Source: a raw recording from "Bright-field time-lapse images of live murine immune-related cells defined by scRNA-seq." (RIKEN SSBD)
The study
Single live mouse cells were filmed in bright field, then isolated by an automated cell picker and profiled by single-cell RNA sequencing, which gave each cell its type. One set covers three cell lines (T cell, leukemia, hematopoietic progenitor), apparently imaged as a mixture (inferred from the file name); the other covers primary blood CD4+ T, CD8+ T and B cells.

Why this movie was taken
It is one of many recordings pairing a live cell's appearance with its sequencing-defined type; it was not chosen for any event. This cell was assigned to the T cell line. No treatment or control is recorded; medium, temperature and substrate are unknown. Nikon Ti2-E inverted microscope, 20x objective, one focal plane, no fluorescent marker: grey levels are optical contrast and depend on focus. 30 frames, 1 min apart, 0 to 29 min. The field is a 32 x 32 µm crop, enlarged 4x (0.08 µm per pixel as shown; original 0.32 µm), with fixed contrast and no frames dropped or averaged. The crop appears re-centred on the cell in each frame (inferred), so travel across the dish cannot be read.

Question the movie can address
How do the outline, size, internal texture and surroundings of this cell behave over 29 min, if they change at all?

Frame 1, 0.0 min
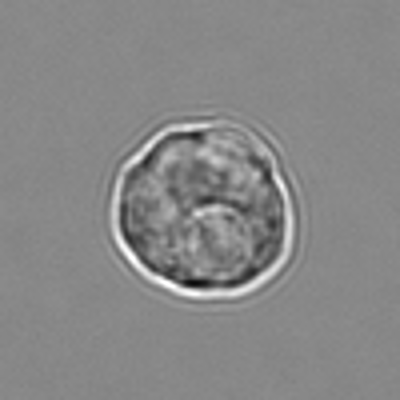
This is a single mouse T-line cell, a lymphocyte adapted to continuous growth in culture. At about 14 µm across it is roughly twice the width typical of resting blood T cells, as expected of a cycling, blast-like cell. In such cells a large nucleus usually fills most of the volume, with mitochondria and vesicles crowded into the remaining cytoplasm. Beneath the membrane, a contractile actin-myosin cortex holds the cell round against internal pressure; where it weakens or detaches, the membrane can bleb, and where actin polymerises, it can push out ruffles or a leading edge. The recording asks how much this surface and interior rearrange in half an hour without a known stimulus.

At the start the cell is rounded and apparently intact, with a continuous, sharply refracting edge and no neighbour or debris around it. The outline is faceted rather than circular, and along the upper right flank a shallow cap bulges between two dark notches, with a weaker edge and finer texture. This is probably a low bleb or ruffle, so the cortex may already be active. Inside, a curved boundary caps a roundish compartment about 6 µm wide, below the cell's centre, possibly a nuclear lobe or fold, or a vacuole; one unlabelled focal plane cannot tell which.

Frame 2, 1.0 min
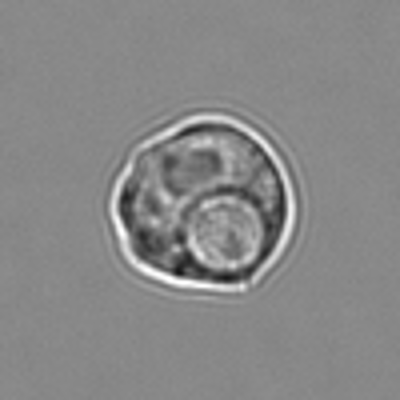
The T cell is reshaping its surface within a minute, which points to a mechanically active cortex rather than a passive sphere. The upper right cap and its notches have given way to a smooth arc, fitting the earlier reading of a short-lived bleb or ruffle. Meanwhile, the left flank has become indented and the lower right edge is drawn into a sharp corner, while overall width stays near 14 µm. Local contraction and release of cortical actin-myosin could shift the contour this way without swelling, although a loosely attached cell rolling over could also contribute.

Inside, the curved boundary now closes into a ring about 6 µm across. Its contrast is the reverse of the cell edge, with the bright side inward, so its contents may be less refractive than the surrounding cytoplasm. That favours a fluid vacuole, a nuclear lobe or a dilute bleb seen face-on. Because focus also changes ring contrast, the compartment may have moved or turned into focus rather than formed anew.

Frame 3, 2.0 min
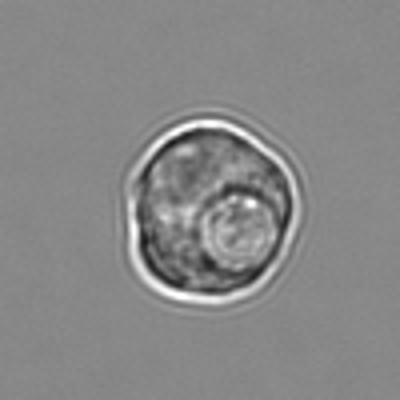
The T cell keeps remodelling its surface while holding its size. The sharp lower right corner has relaxed into a smooth arc, the upper right flank has flattened, and the long axis has turned from side to side to top to bottom, at about 14 by 15 µm. Corners that come and go within a minute fit shifting cortical tension at roughly constant volume, with little sign of swelling. The edge is faint at a small upper left shoulder, possibly a shallow bleb or fold. The interior pattern also turns roughly 20° anticlockwise as viewed, so rolling of the cell, or of its contents beneath the cortex, probably explains part of the change.

The round compartment stays about 6 µm wide and keeps its inward bright rim, and this turn carries it closer to the right edge. Holding its shape while the cell deforms makes a transient bleb less likely and favours a vacuole or nuclear lobe. A bright spot at its upper rim may be a refractile granule or droplet that moved or came into focus. The dark patch above has blurred, so organelles have probably shifted in depth too.

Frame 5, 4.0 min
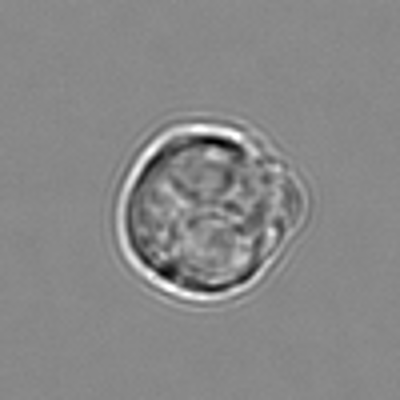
The T cell pushes out a broad, thin protrusion on its right flank, the clearest sign so far of an active surface. At 3 min the cell narrows to about 13 by 15 µm and its edge weakens across the top and upper right. A minute later, a pale bulge extends about 2 µm beyond the body, bounded by a faint edge, with granular texture along its base. It could be a bleb, driven by pressure where membrane leaves the cortex, or a ruffle driven by actin polymerisation. It resembles the cap at 0 min, so protrusion may recur, though rolling means the same patch of cortex need not be involved.

The round compartment remains about 6 µm wide at 3 min but shows concentric rings, then fades at 4 min to a rim that can only just be followed, and now lies nearer the bottom edge, about a quarter turn from the bulge. It has probably moved in depth rather than dissolved, and the bulge did not form directly over it. The bright spot now lies outside its rim at 3 min, suggesting a separate granule. A second rounded outline above could be another nuclear lobe.

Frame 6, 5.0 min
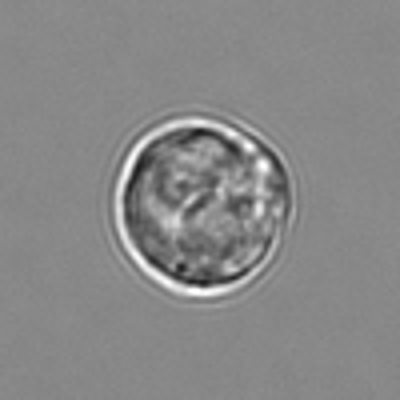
The T cell is drawing its right-hand bulge back toward the body, leaving a broad, shallow cap instead of a projecting lobe. The cell narrows from about 15 to 14 µm across, and a smooth but still thin edge spans the upper right flank. A row of bright granules or membrane folds lies inside that edge, roughly along the former base of the bulge. In other cells, a bleb retracts over one to two minutes as a cortex re-forms beneath its membrane and is contracted, probably by myosin (PMC4632591); that timing fits here, but a subsiding ruffle could look similar.

The interior rearranges more than the outline. The round compartment is no longer recognisable, and a short oblique band crosses the centre, possibly a fold between nuclear lobes. The dark spot near the lower left edge has faded and cannot be matched securely, so some rolling is possible. Tilt or a change in depth is likelier than loss of the compartment, so its disappearance says little about whether it is a vacuole or a nuclear lobe.

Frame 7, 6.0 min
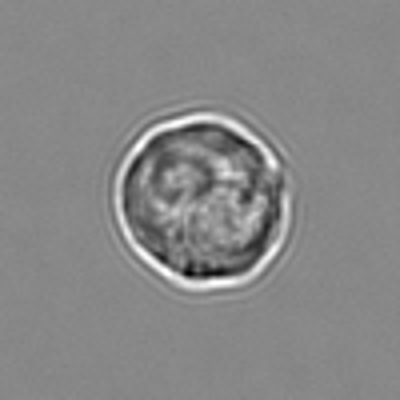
The T cell has nearly finished taking in its right-hand cap. A strong edge again runs along the upper right flank, and only a gap about 2 µm long on the right remains weak and slightly notched. The row of bright granules or folds at the cap's base has gone, as expected if the cortex has re-formed there and folded membrane has smoothed out, though a focus shift could also hide them. The rest of the contour becomes faceted, with a flattened lower edge and blunt corners at the upper left and lower right, while the cell stays about 14 µm across. Tension is therefore probably being redistributed around the cortex, with no clear swelling or shrinkage.

Inside, the oblique band is lost and two rounded domains lie side by side: one about 5 µm wide with a dark border at the upper left, and a larger granular one at the lower right. The larger is about 6 µm wide and lies where the round compartment lay at 1 min, so it is probably the same body out of focus, though its rim is too faint to be certain. The smaller could be a nuclear lobe or clustered organelles.

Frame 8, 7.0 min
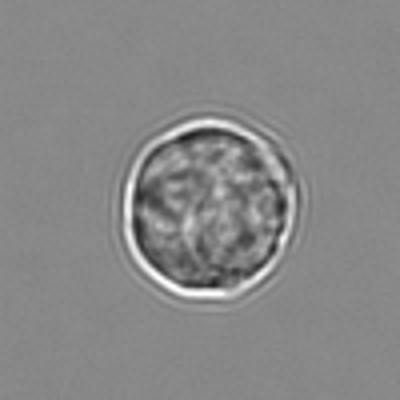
The T cell has closed the remaining gap in its right edge, but the cortex there has not settled. A thin, continuous rim now crosses the former notch, while just above it the edge splits into an inner band and a faint outer arc less than 1 µm beyond. This could be a new shallow bleb or ruffle starting beside the old one, or membrane overlapping at a different depth; one frame cannot decide. The blunt lower right corner has rounded off, and the cell stays about 13.5 by 14 µm, so it is still redistributing tension without clear volume change.

Inside, the two rounded domains have given way to finer mottling, crossed by a curved bright line below centre that may be a nuclear fold. The coarse pattern still matches that of a minute ago if it is turned about 20° anticlockwise, so the cell or its contents have probably rolled while focal depth also shifted. Such wholesale change weakens the reading of those domains as distinct nuclear lobes.

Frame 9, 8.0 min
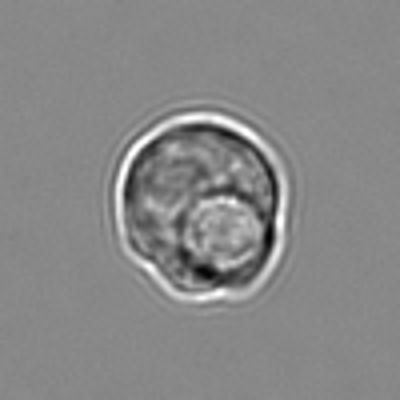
The T cell has drawn in its surface around a lower lobe: the lower left flank is now concave, the right flank slightly waisted, and a small notch dents the bottom. The split upper right edge is again a single smooth rim, so any bleb or ruffle starting there did not develop. At about 13.5 by 15 µm the cell has lengthened slightly without clear swelling, consistent with local cortical contraction pushing contents elsewhere.

Inside this lobe, a round compartment about 6 µm wide is sharply outlined again, with the inward bright rim seen at 1 to 3 min. The matching size, contrast and place suggest the same structure returned to view, so it had not dissolved when it was lost at 5 min. Its mottled interior does not separate a nuclear lobe from a vacuole, because textured cytoplasm above or below would look the same. A dilute bleb facing the objective or the dish, turning into profile as the cell rolls, also remains possible. The very dark patches beside it are probably crowded organelles or a deep fold.

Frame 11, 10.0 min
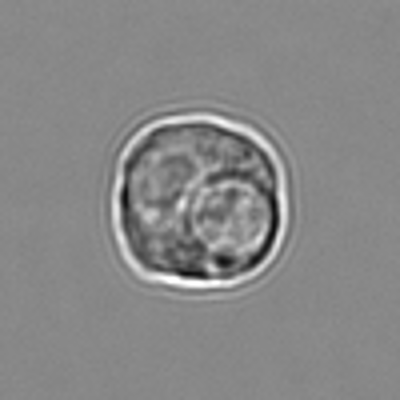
The T cell elongates, then rounds up again, as expected if contraction moves around its cortex and squeezes the contents from one region to another. At 9 min it stretches to about 13.5 by 15.5 µm, with a blunt lobe at the top set off by a new indentation on the upper left, while the lower left hollow flattens. By 10 min that lobe has been drawn in, and the cell is about 14 µm across both ways with a boxy outline. Its edge stays continuous, with no clear sign of lasting swelling or shrinkage.

Between 9 and 10 min the interior also turns about 20° anticlockwise as viewed, taking the round compartment from the lower right toward the right and the fainter rounded domain opposite it along too. Either the loosely held cell rolls, or its contents turn beneath the cortex. The compartment stays about 6 µm wide, though its rim looks notched at 9 min; outlasting this deformation makes a single short-lived bleb less likely. Dark patches now mottle its interior and could be chromatin or nucleoli, but organelles above or below a vacuole would look similar.

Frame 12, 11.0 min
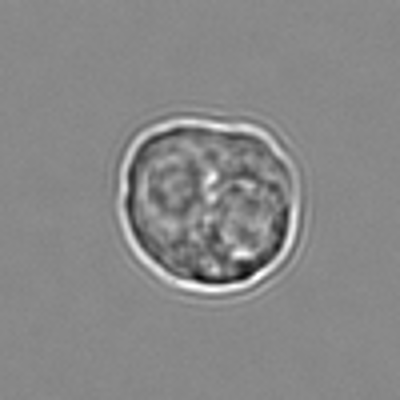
The T cell shifts its contour again without changing size, so tension is probably still moving around the cortex. The boxy lower left corner is drawn into a long slope and the bottom rounds out, while a low shoulder forms at the upper right between two shallow dents. The edge just below this shoulder is thin, so a slight bleb or ruffle may be starting there, but it does not yet project. The cell remains about 14 µm across.

The round compartment stays beside the right flank, still about 6 µm wide, but its rim breaks up, leaving an upper arc and a bright spot at its lower edge. Because the dark patches below it keep roughly their places, a small tilt or focus change is likelier than dissolution or a large in-plane roll. The upper left domain persists, and a row of bright spots now lies between the two. These could be granules or vesicles gathered in a cleft between nuclear lobes, or the fold itself seen at another depth.

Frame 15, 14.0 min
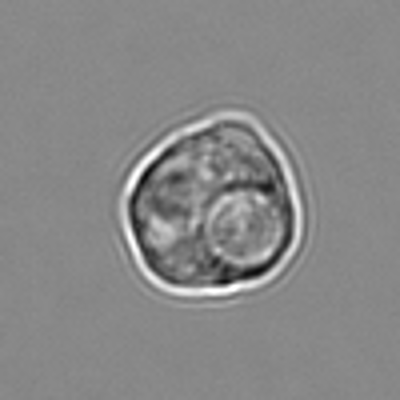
The T cell ends up pear-shaped after its top and right edges briefly lose definition, then gathers its surface around a blunt upper right lobe. At 12 min its right flank is drawn to a point. At 13 min the upper edge fades and doubles while the right edge thins, as before the bulge at 4 min. By 14 min a strong, continuous rim encloses the lobe, with flatter flanks either side. Uneven cortical contraction probably pushed cytoplasm into this lobe; tilting could also explain the passing weak edge. At about 14 to 15 µm across, the cell shows no clear swelling.

The interior turns a further 20° anticlockwise at 12 min, setting the compartment and the opposite domain side by side, then turns back about as far by 13 min. It therefore rocks rather than spinning steadily. The round compartment shows concentric rings at 12 min, blurs at 13 min, then returns sharply near the right flank, still about 6 µm wide. These changes fit a persistent, roughly spherical body passing through focus. Its nearly circular rim inside a distorted cell suggests internal tension or stiffness, as in a vacuole, but a nuclear lobe remains possible.

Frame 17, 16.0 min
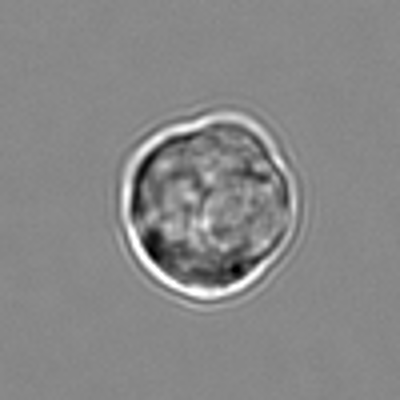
The T cell relaxes its pear shape while the edge of its right flank, beside the round compartment, thins. At 15 min a small notch marks the upper end of this stretch, and the lower right rim is faint and doubled. By 16 min a continuous edge bounds the flank as a low cap, though the notch remains and the rim is still weak at its outermost point. The outline there does not advance measurably, so a slight tilt fits as well as a small bleb or ruffle. The upper lobe persists with a shallow hollow to its left, and the bottom narrows. At about 14 by 15 µm, the cell is probably still shifting cortical tension without swelling.

The compartment's rim fades at 15 min, though it can still be followed almost all round, and is barely traceable at 16 min. The dark band above it keeps its place, so a change in depth is likelier than bursting or in-plane rolling. A dark patch inside its lower left at 15 min remains faintly visible; it could be a nucleolus or an overlying organelle, so nuclear lobe versus vacuole stays open.

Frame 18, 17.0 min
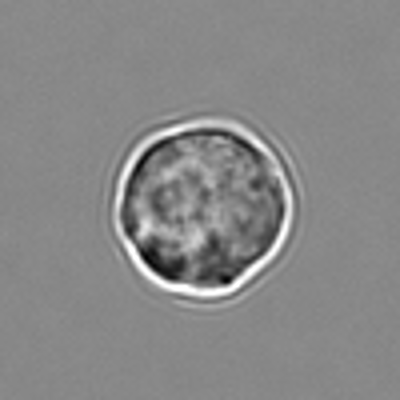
The T cell draws in its upper lobe and rounds up, repeating its cycle of distortion and recovery. The lobe and the hollow beside it merge into a smooth arc, and the right-hand cap becomes a strong, continuous rim with only a slight weakness at its former upper notch, so that bulge did not grow. At about 14 by 14 µm, the cell has shortened without shrinking clearly. Distortion now lies at the opposite end, where shallow dents on the lower left and lower right set off a blunt, flat-bottomed lobe. Cortical contraction has probably eased at the top and strengthened around the lower flanks.

The dark patch at the lower left and the dark spot near the bottom edge keep roughly their places, arguing against a large in-plane roll. The round compartment can no longer be traced, while a mottled domain on the left stands out more. Given its earlier returns, the compartment has probably left focus through tilt or movement in depth; this frame does not settle its identity.

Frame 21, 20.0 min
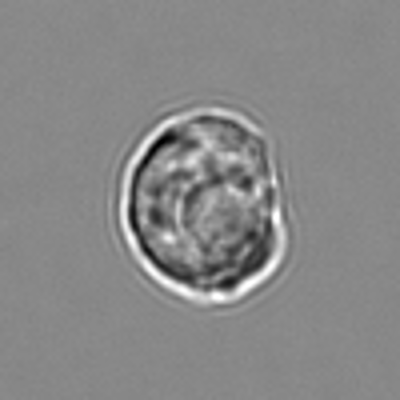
The T cell disrupts and then partly rebuilds its right flank, the largest surface disturbance since the bulge at 4 min. The rim at 18 min is thin but traceable there. At 19 min it breaks into fragments around a ragged lower right notch, and by 20 min a thin, beaded edge spans a flattened flank. Membrane folding or ruffling over a locally contracting cortex fits, as does tilt carrying part of the edge out of focus. The cell lengthens to about 13 by 15.5 µm without clear swelling, so contents have probably been squeezed along its axis; nothing suggests lasting rupture.

The round compartment returns sharply at 18 min, 6 to 7 µm wide, vanishes at 19 min and is partly traceable at 20 min, again favouring a persistent body moving in depth. Its bright side now faces outward, like the cell edge, so my earlier inference of less refractive contents is unreliable: focus can reverse this contrast. Nuclear lobe, vacuole or a bleb seen face-on remain possible.

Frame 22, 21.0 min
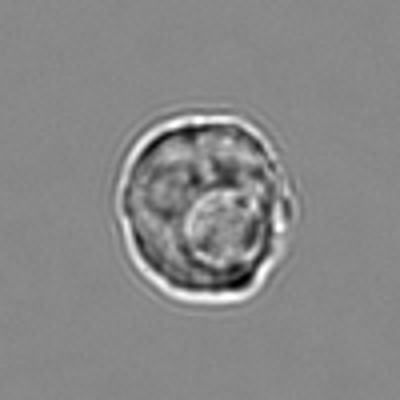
The T cell keeps working on its right flank, where a thin, shallow cap now stands about 1 µm outside a bright inner band. Just below it, the strong, convex lower right rim of a minute ago has been drawn into a concave dent. A small bleb or ruffle beside a locally contracting patch of cortex would fit, with the inner band as its base or a membrane fold, but tilt could also split the edge this way. The rest of the contour is continuous and rounder, at about 14 by 15 µm, so the cell has shortened slightly without clear swelling.

The round compartment is again outlined almost completely, about 6 µm wide and in nearly the same place, with its bright side facing inward. This reversal within a minute strengthens the view that a persistent body is shifting through focus. Its contents stay mottled, which still does not separate a nuclear lobe from a vacuole under textured cytoplasm.

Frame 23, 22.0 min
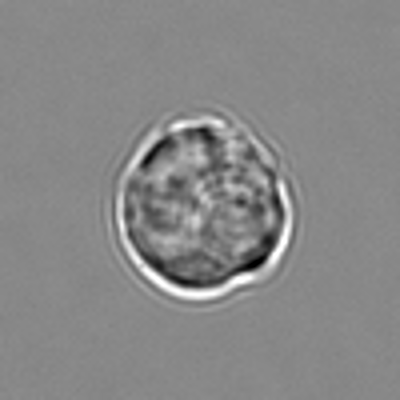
The T cell restores a strong, convex rim along its right flank, taking in the cap, while the disturbance moves to neighbouring stretches of cortex. The upper right flank flattens behind a thin edge with granular texture beneath it, and the lower right dent now lies about 3 µm nearer the bottom. Weak edge and dent have shifted in opposite directions around the contour, which a simple in-plane roll would not do. Local contraction and relaxation of the cortex fit better, though tilt could still contribute. At about 14 by 14.5 µm, the cell shows no clear swelling.

The round compartment is again untraceable, yet a small dark spot that lay inside its outline at 21 min appears to keep its place. That spot is therefore probably an organelle at another depth, rather than certain evidence of chromatin inside the compartment. Many fine granules now fill the region above it, perhaps vesicles or mitochondria brought into focus as the compartment left it.

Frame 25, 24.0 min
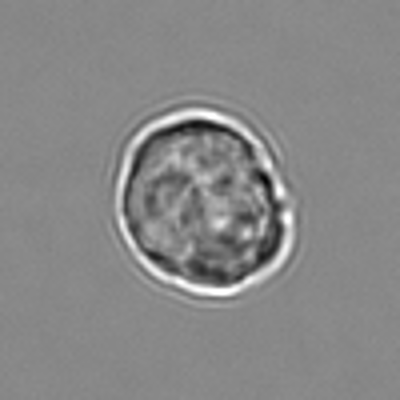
The T cell fills out its flattened upper right flank into a broad, thin-edged cap, then pulls it back within a minute. At 23 min the cap is convex, with granular texture beneath it and a dark inner arc near the right edge; meanwhile the lower right dent has smoothed away. By 24 min a strong rim has returned over the top and the flank is flat again, ending in a beaded edge with a small notch on the right. This sequence fits a low bleb or ruffle retracting as the cortex contracts, with the notch a possible membrane fold, though tilt could also thin the edge. The cell rounds to about 14 µm, then lengthens to about 14 by 15 µm, without clear swelling.

The round compartment is not securely traceable, with only a possible arc at 23 min. At 24 min, fine bright lines meet near the centre beside a dark-bordered left domain, perhaps clefts between nuclear lobes. Two bright spots at the lower right are probably granules newly in focus.

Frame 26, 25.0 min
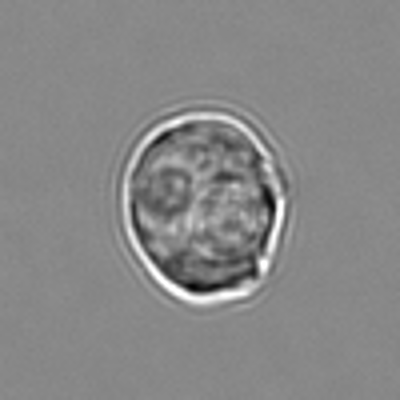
The T cell draws in its lower right flank by roughly 1.5 µm, so the contracted stretch of cortex now lies below the notch seen a minute ago. That notch has given way to a strong rim, while a bright, pinched corner with a weakened edge appears about 5 µm farther down, probably a membrane fold beside the contracting cortex. The dark-bordered domain on the left hardly moves, so a large in-plane roll is an unlikely cause. Just above, a short beaded edge with a faint outer arc could be a residual low ruffle or a tilted edge. The cell narrows to about 13 by 15.5 µm, consistent with its contents being squeezed lengthwise without clear swelling.

Inside, the left domain now has a nearly closed dark border about 4 µm wide around a small central spot, perhaps a nuclear lobe with a nucleolus or clustered organelles. The two bright granules and the central bright lines have gone, probably out of focus. A granular, rounded area about 6 µm wide fills the round compartment's usual region beneath a short dark arc. Its size and place suggest the same body slightly out of focus, though its rim is too faint to be certain.

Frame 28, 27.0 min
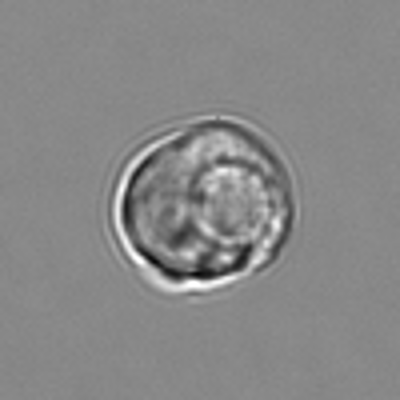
The T cell spreads a thin-edged cap from its upper right flank around much of its right side, the broadest of these surface disturbances. At 26 min the pinched lower right corner has smoothed out, while a faint edge lies outside a paler band at the upper right, ending in a bright notch. By 27 min this weak edge runs from the top to the lower right, with bright granules or folds inside its lower end. The outline on the right moves out by only about 0.5 µm, so a low bleb or ruffle fits, but much of the change could be tilt lifting this flank out of focus. The cell rounds from about 13 by 15.5 to 14.5 by 14 µm, so its contents are being redistributed without clear swelling.

The round compartment shows concentric rings, then returns sharply, still about 6 µm wide, where the granular area lay at 25 min; that area was probably the same body out of focus. The left domain loses its closed border, which a change in depth could explain equally well, so whether it is a discrete lobe stays unsettled. Nuclear lobe versus vacuole remains open.

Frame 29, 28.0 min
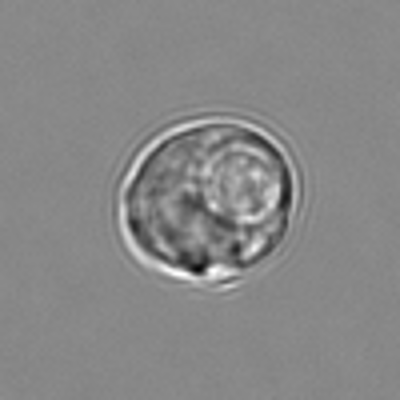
The T cell regains a strong, smooth rim over the top and upper right within a minute, but its contents fill the cap there rather than the cap being drawn in. The upper right outline stays as far out as before, while the round compartment has moved into that space. Only along the lower right does the surface retract slightly, and there a thin edge remains with a bright streak inside it, possibly folded membrane or granules. The bottom now has a bright, pinched gap with a faint outer arc, perhaps a membrane fold or small bleb beside contracting cortex. At about 14 by 13.5 µm, the cell looks slightly more compact, but one focal plane cannot show a volume loss.

The round compartment has shifted about 1.5 to 2 µm toward the upper right, narrowing its gap to the edge there from about 2.3 to 1 µm, while staying about 6 µm wide and nearly circular. Cortical contraction may have pushed it there with the surrounding cytoplasm, although rolling or tilt could shift both its position and the edge contrast. Its rim is doubled along the upper side, a probable focus effect, and its contents remain mottled, so nuclear lobe versus vacuole is still unresolved.

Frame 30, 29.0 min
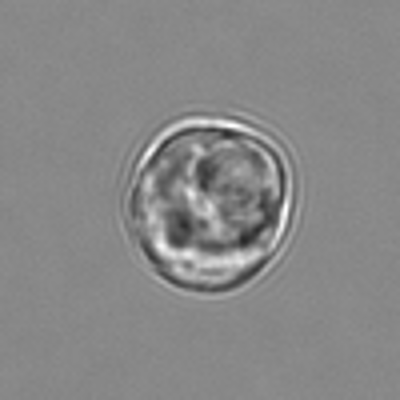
The T cell ends the recording with a broad, pale cap across its bottom, about 3 µm deep, where the pinched gap lay a minute ago. Its thin, continuous outer edge and bright inner band resemble the 4 min bulge, so the pinch may have opened into a low bleb or ruffle. The outer contour advances only slightly, however, so contents drawing away from the membrane, or tilt, could also produce this appearance. The left edge has weakened too, while the top and right stay firm. The cell narrows to about 13 by 14 µm, and its projected area is now about 10% below its earlier average; rounding, tilt or the weakened edge could each account for this, as the area also dipped and recovered when the edge faded at 13 min.

The round compartment loses its full ring, leaving bright arcs outside a darker interior beneath the upper right rim. Its contrast may have reversed again, as at 18 min, which fits another change in depth; nuclear lobe versus vacuole remains unresolved. Over 29 min, this cell repeatedly deforms and recovers without dividing or visibly lysing, consistent with ongoing cortical remodelling in a living cell.

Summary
This mouse T-line cell probably holds its shape through a contractile actin-myosin cortex working against internal pressure. Local contraction would draw the surface in and push contents elsewhere; weakened cortex or actin polymerisation could let a bleb or ruffle form. Its surface behaved this way throughout, although actin and myosin were not imaged. A low cap at 0 min was gone by 1 min, and a bulge about 2 µm high at 4 min was nearly taken in by 6 min. The cell became pear-shaped at 14 min and rounded again by 17 min. Its right flank was disrupted at 19 min and rebuilt over the next three minutes. A broad thin-edged cap spread there at 27 min; by 28 min contents had moved into its upper part and a strong rim had returned. A pale cap occupied the bottom at 29 min, unresolved when recording ended. Inside, a round compartment about 6 µm wide repeatedly appeared and disappeared, probably moving through focus, and its bearing swung irregularly by about 100° around the cell. The cell neither divided nor visibly lysed.

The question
The movie answers partly. The outline clearly changes from minute to minute, by about 0.3 µm on average: compare the cap at 0 min, faceted contour at 6 min, pear shape at 14 min, dented flank at 22 min and bottom cap at 29 min. Three other T-line cells filmed the same way change by a similar amount, so this is not peculiar to this cell. Widths stay mostly 13 to 15.5 µm; projected area is about 10% lower in the last two minutes, but weakened edges, tilt or rounding could cause that, and one focal plane cannot establish volume. Internal texture also changes strongly; the compartment is sharp at 8, 14, 18 and 27 min and untraceable at 17 and 22 min. Some of this is in-plane turning of the interior, in steps of about 20° near 2, 7, 10 and 12 min, the last reversed by 13 min. Whole-cell rolling, depth changes and true rearrangement cannot be fully separated. The surroundings stay empty, with no neighbour or shed fragment visible within the crop. Migration cannot be judged.

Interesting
1. The roughly 6 µm compartment stays nearly circular while the cell deforms, and probably persists. None of the three other T-line cells shows one, so it is not a standard nuclear feature of the line visible in this optics. It could be a vacuole or nuclear lobe; a long-lived bleb seen face-on is less likely. A dilute interior would not decide, since nucleoplasm can also be less refractive than cytoplasm, as in HeLa cells (PMC8816383). I am fairly sure of persistence, unsure of identity. A live DNA dye, membrane dye and z-stacks would distinguish these.

2. Weak, thin edges recur mainly on the right and upper right, before one appears at the bottom at 29 min. A weak cortex or polarity there is possible, but two of the three other T-line cells and a leukemia cell also show weaker edges toward the right, so uneven optics may cause much of this bias. The compartment and interior turned while the weak side did not, which also argues against one fixed patch of cortex. Confidence in a biological bias is low. Tracking surface-bound beads alongside labelled actin, myosin and centrosome would test it.

3. Caps come and go within one to three minutes without producing a lasting leading edge, unlike the long protrusions of two leukemia cells in the same dataset. The 4 min bulge clearly retracts; several later caps change edge contrast more than outline, so tilt may contribute. This could be non-productive blebbing or ruffling of poorly attached cells, or mild stress. I am fairly sure of the reversals, not the cause. Faster imaging with a membrane and actin reporter, myosin or Arp2/3 inhibition, adhesive substrates and a viability dye would help.

